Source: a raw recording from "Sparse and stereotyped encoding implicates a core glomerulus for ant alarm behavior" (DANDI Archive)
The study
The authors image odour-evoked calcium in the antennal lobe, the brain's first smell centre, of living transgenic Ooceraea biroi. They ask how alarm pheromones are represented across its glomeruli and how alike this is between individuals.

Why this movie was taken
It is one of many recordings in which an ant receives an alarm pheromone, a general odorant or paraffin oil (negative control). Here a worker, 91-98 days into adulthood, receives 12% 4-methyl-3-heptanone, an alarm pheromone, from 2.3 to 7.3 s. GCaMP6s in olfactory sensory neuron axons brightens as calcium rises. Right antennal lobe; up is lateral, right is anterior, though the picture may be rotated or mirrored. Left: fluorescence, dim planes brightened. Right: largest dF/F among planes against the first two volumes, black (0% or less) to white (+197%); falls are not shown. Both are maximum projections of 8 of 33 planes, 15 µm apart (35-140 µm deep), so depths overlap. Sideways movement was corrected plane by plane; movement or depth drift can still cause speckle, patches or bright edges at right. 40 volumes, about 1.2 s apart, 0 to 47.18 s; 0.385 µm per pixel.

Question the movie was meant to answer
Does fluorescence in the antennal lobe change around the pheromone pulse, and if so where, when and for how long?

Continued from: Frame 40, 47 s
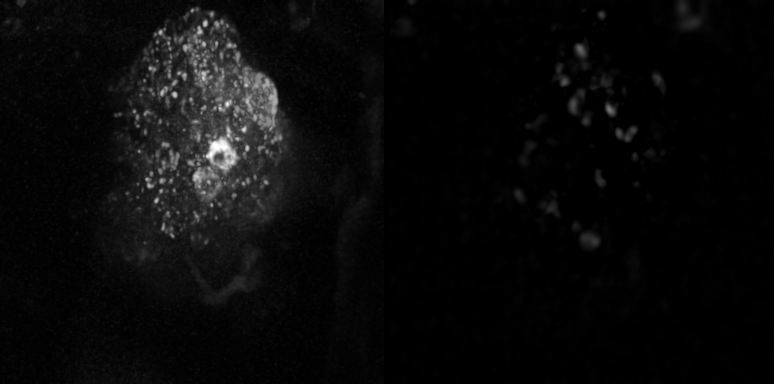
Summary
Sensory neurons of the antenna send axons into glomeruli of the antennal lobe, where spikes let calcium in and drive transmitter release onto projection neurons and local interneurons. GCaMP6s reports this presynaptic calcium. No clear response appears before or at pulse onset (2.3 s). From 5 to 7 s, calcium builds in a crescent bordering the bright ring's rounded neighbour. A hooked patch across the ring emerges at 6 to 7 s and strengthens more slowly, and a weaker ring-shaped patch near the lobe's edge accompanies them. The crescent plateaus at 8 to 10 s and stays strong until about 13 s, perhaps because pheromone lingers, while most of the lobe remains quiet. Tissue movement increases at 15 s and becomes severe at 18-19 and 22-23 s, with a smaller bout at 27 s. Weak patches near the two main sites return at 21 and 24 s, but the ring and its neighbour are then dimmer than at rest, so a residual offset may contribute. A separate arc appears at 33 s and fades slowly. At 47 s, scattered patches probably reflect another slight shift.

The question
Yes for where and when, only partly for how long. Fluorescence rises at two small sites: the crescent from 5 s, late in the pulse, and the hook from 6 to 7 s, near its end; the ring-shaped patch near the edge is a weaker third. The frames from 7 to 13 s show this best. A second recording from this ant with the same pheromone shows all three sites, in the same shape and with similar onsets, so slow drift is an unlikely cause. Sites in three recordings from other ants also rise from about 5 to 6 s, which suggests the lag is mostly odour delivery. Both main sites outlast the pulse, the crescent until at least 13 s and the hook until at least 17 s. In the second recording they stay raised for roughly 20 s, so the weak patches at 21 to 25 s here may be the tail of the response, but jolts prevent a firm duration. No paraffin oil trial was examined, so a response to the air switch itself is not excluded. Gaps between displayed planes could hide other responding glomeruli. Such sparseness fits related work, in which 4-methyl-3-heptanone activated only a few of about 500 glomeruli (PMC11265976).

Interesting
First, the crescent occupies only one border of the rounded neighbour, and does so again in the second recording. It could be uneven input within one glomerulus, or another glomerulus overlapping it in depth. I favour overlap, with low confidence; examining single planes with finer depth sampling would test this.

Second, the brain is displaced in bouts, and those at 18 and 22 s pass through similar stages. Muscle or gut contractions could push it along the same path. In the second recording a displacement begins before the pulse, so these bouts need not be an alarm reaction. I am fairly confident of displacement but not of its cause. A calcium-insensitive red label, filming of the body and oil trials would help.

Third, the arc arises at 33 s, almost 26 s after the pulse, while nearby anatomy changes little, and the second recording shows no comparable lasting arc. It could be spontaneous firing or a new stimulus; confidence is low, because local deformation could mimic it. Long recordings without odour, an odour sensor at the antenna and recordings after removing the antenna would separate these.

